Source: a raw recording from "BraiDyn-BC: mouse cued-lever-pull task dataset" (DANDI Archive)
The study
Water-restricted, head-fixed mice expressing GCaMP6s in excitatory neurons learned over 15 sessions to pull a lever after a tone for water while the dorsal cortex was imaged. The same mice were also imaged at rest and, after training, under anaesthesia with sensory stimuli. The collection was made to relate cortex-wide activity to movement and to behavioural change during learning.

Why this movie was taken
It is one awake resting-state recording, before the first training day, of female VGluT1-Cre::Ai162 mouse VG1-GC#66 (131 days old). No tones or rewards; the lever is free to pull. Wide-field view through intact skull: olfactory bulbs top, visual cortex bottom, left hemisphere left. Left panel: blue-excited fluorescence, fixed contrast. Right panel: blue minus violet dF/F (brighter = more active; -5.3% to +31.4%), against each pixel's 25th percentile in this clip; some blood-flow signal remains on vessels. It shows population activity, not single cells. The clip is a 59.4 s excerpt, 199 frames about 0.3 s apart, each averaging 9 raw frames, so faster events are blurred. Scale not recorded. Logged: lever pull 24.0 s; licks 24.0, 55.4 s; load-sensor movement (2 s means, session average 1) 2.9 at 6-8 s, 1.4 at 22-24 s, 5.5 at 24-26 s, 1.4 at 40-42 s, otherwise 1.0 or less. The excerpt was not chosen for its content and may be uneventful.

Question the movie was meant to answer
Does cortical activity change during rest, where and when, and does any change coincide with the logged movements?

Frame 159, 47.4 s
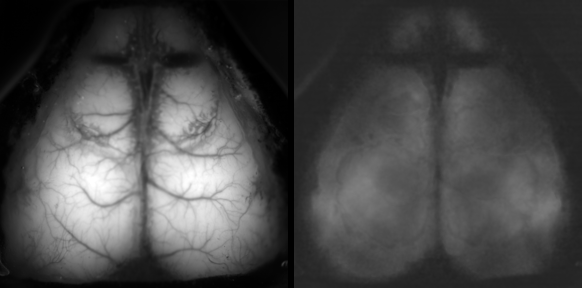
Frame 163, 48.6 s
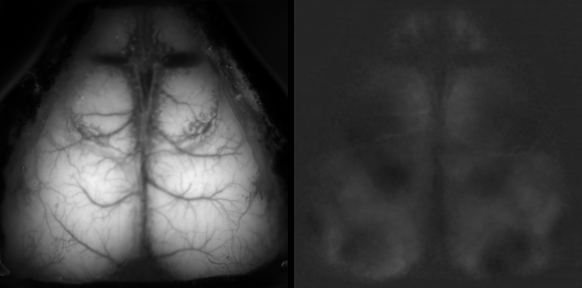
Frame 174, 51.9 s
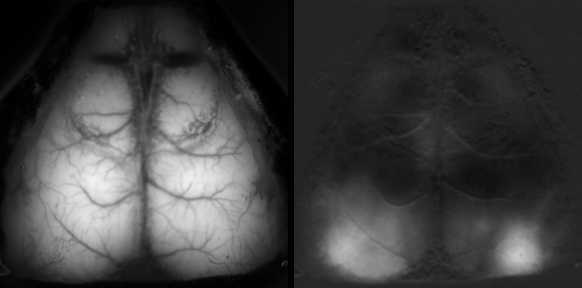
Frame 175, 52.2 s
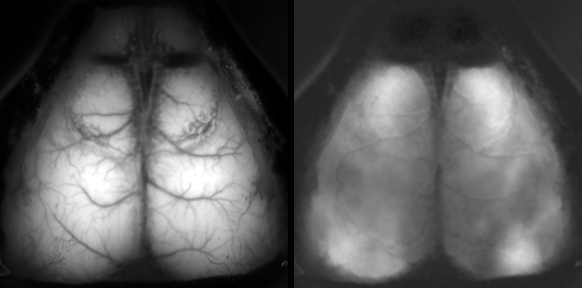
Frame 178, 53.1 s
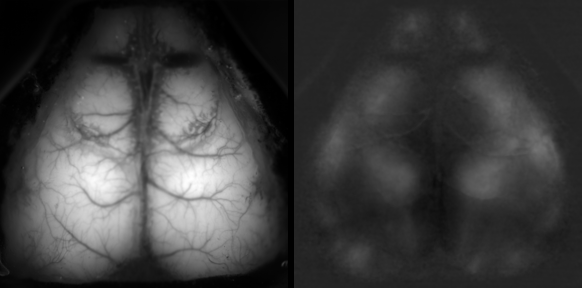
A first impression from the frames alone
Visual cortex alone fires straight out of the deepest cortex-wide trough. Seen and measured in the notes: at 49.2 s nearly all dorsal cortex is at its floor. One frame later visual cortex reaches about 27% (left) and 18% (right), while frontal and central areas stay near or below baseline. Frontal, lateral and central areas join only about a second later (50.4-50.7 s). After the earlier trough at 37.8 s, somatosensory areas recover first and visual cortex stays low, so a silent cortex does not restart from a fixed place. Inference: rebound of visual thalamus or local recurrent circuits after hyperpolarisation could produce this, as could an eye movement or a real visual input that happened to fall in the trough.

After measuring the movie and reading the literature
Visual cortex flares first after a cortex-wide dip
In a resting mouse, both visual cortices lit up within a third of a second of a cortex-wide dip while the frontal cortex stayed dark, but similar flares also occur without a dip, most dips are not followed by one, and what triggers them could not be tested here.

Eye tracking, EEG/EMG and thalamic recording, which a causal claim needs, are not available. What follows establishes an event and a weak association, not a mechanism.

The picture is real. At 49.2 s nearly all dorsal cortex is low. One frame later both visual cortices stand at +25% and +17% and retrosplenial cortex at 5-7%, while frontal, lateral and trunk somatosensory areas are near or below baseline. Those areas rise modestly at 50.4-50.7 s, when visual cortex has fallen. Uncorrected blue shows the same jump. Corner brightness rises too, but only as scattered fluorescence would predict. A 0.2 px whole-field shift follows the brightness pattern (R2 0.88); since the authors registered blue frames rigidly, I infer registration leakage, though a small movement is possible.

Averaging of nine raw frames hides order within 0.3 s but cannot make a visual-only map. 'Deepest trough' is unsettled: most visual and somatosensory pixels are clipped at 49.2 s, whereas unclipped blue is lower at 37.8 s. After that earlier trough somatosensory and lateral cortex return first. Across four awake movies the first area varies: visual in 14 of 39 troughs, lateral 12, frontal 8, somatosensory 2, none 3. The statement that restart has no fixed place holds.

Visual-alone events appear in 4 of 4 awake movies. Starting from a low cortex: 7 of 17 events, in 3 of 4 movies, 2 of 3 resting movies and 1 of 2 other mice (frames). Against matched frames this is more than chance (p about 0.002), but without the discovery event the resting movies give 3 of 7 (p 0.029 matched, 0.07 circular shift), and other mice 2 of 4 (p 0.053, 0.11).

Is visual cortex special? One measurement says perhaps: where the first area rose alone, it was visual in 9 of 10. But visual-alone events are the commonest kind at all times, and their low-start share does not differ from other areas (7/17 vs 2/11, p 0.25; 9/32 vs 10/46, p 0.60). Only 7 of 40 troughs lead to one. A special visual rebound is therefore not supported, nor refuted.

Imaging was in darkness. Saccades are a strong untested candidate, since mouse V1 responds to them without retinal input. Occipital events are known in REM sleep. The nearest opened paper shows variable-focus restarts in anaesthetised rats. What remains new is a small waking example in mice, best tested with the dataset's pupil traces over whole sessions.

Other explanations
(a) Saccade- or blink-related activity falling in the dip: about 0.28, UNTESTED. For: PMC9534749 reports V1 saccade responses after retinal blockade, abolished by pulvinar silencing, and 3.1 saccades/min in head-fixed mice; the event is brief and bilateral with low load. Against: PMC9653484 found eye movements did not correlate with its REM occipital pattern during wakefulness.
(b) Visual-thalamic or local visual rebound from the dip: about 0.1, mechanism UNTESTED. For: of 10 troughs whose first recovering area rose alone, 9 were visual and 1 frontal, which goes against my reading; visual rebound also correlates with trough depth (rho -0.41, n=68). Against: visual-alone events dominate at all times (17 of 28 alone events), two of those 9 came 1.8 s after the trough, the depth measure is partly circular, and the low-start share is not higher for visual cortex.
(c) External light: under 0.03. Darkness stated in the paper, none logged, corner residuals unremarkable. Excitation light reaching the eyes is not excluded.
(d) Motion, haemodynamic or display artefact: under 0.03 for the event; clipping does make the trough look more uniform.
(e) Drowsiness or sleep-like pontine-type waves: about 0.04, UNTESTED without EEG/EMG.

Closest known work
Nearest opened: PMC7835516 (passages): widefield calcium in isoflurane burst-suppressed rats; activity leaves suppression at a variable focus, largely mirrored between hemispheres, modulated by thalamus. Same: no fixed restart place. Differs: rat, deep anaesthesia, spread within about 100 ms. Left as new: only that it can be seen in awake GCaMP mice, with a visual/retrosplenial pattern among the restarts.
PMC9653484 (opened, passages): cortex-wide calcium in sleeping mice; transient occipital plus retrosplenial events in REM sleep, rising after pontine waves. Same: areas, brevity. Differs: REM, retrosplenial emphasis, not tied to a global dip.
PMC9534749 (opened, passages): saccades drive V1 without retinal input, via pulvinar. Same: possible cause. Differs: electrophysiology, no cortex-wide state.
PMC10506534 (opened, passages): saccade-responsive cells across mouse visual areas, including under grey screen. Same: possible cause. Differs: cellular, no dip.
PMC10015011 (abstract only): more local wave events on return to wakefulness.
PMC10328504 (abstract only): evoked 120 ms off period then rebound excitation in awake mice.

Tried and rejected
Violet over-correction: rejected. Saturation: rejected. External flash: not supported; my first wording that corners do not change was wrong and is corrected. Head jolt: not the leading reading, not excluded. Visual-specific rebound: not supported, though 9 of 10 lone first recoveries were visual. First area after 39 troughs in awake movies: visual in 14, lateral 12, frontal 8, somatosensory 2, none 3; a minority in every movie. Trough-depth correlation: not relied on, circular. Anaesthetised movies: uninformative.
Averaging and excerpting: each frame averages 9 raw frames, so order within 0.3 s is hidden and visual onset could follow the true trough by anything below about 0.6 s; averaging cannot create a visual-only map. The 25th-percentile baseline comes from this 59.4 s clip, so absolute trough levels depend on the excerpt; the 25-30 point jump between adjacent frames does not. The display floor clips the trough. Only 1 min of a 10 min session was available, so event rates are provisional.

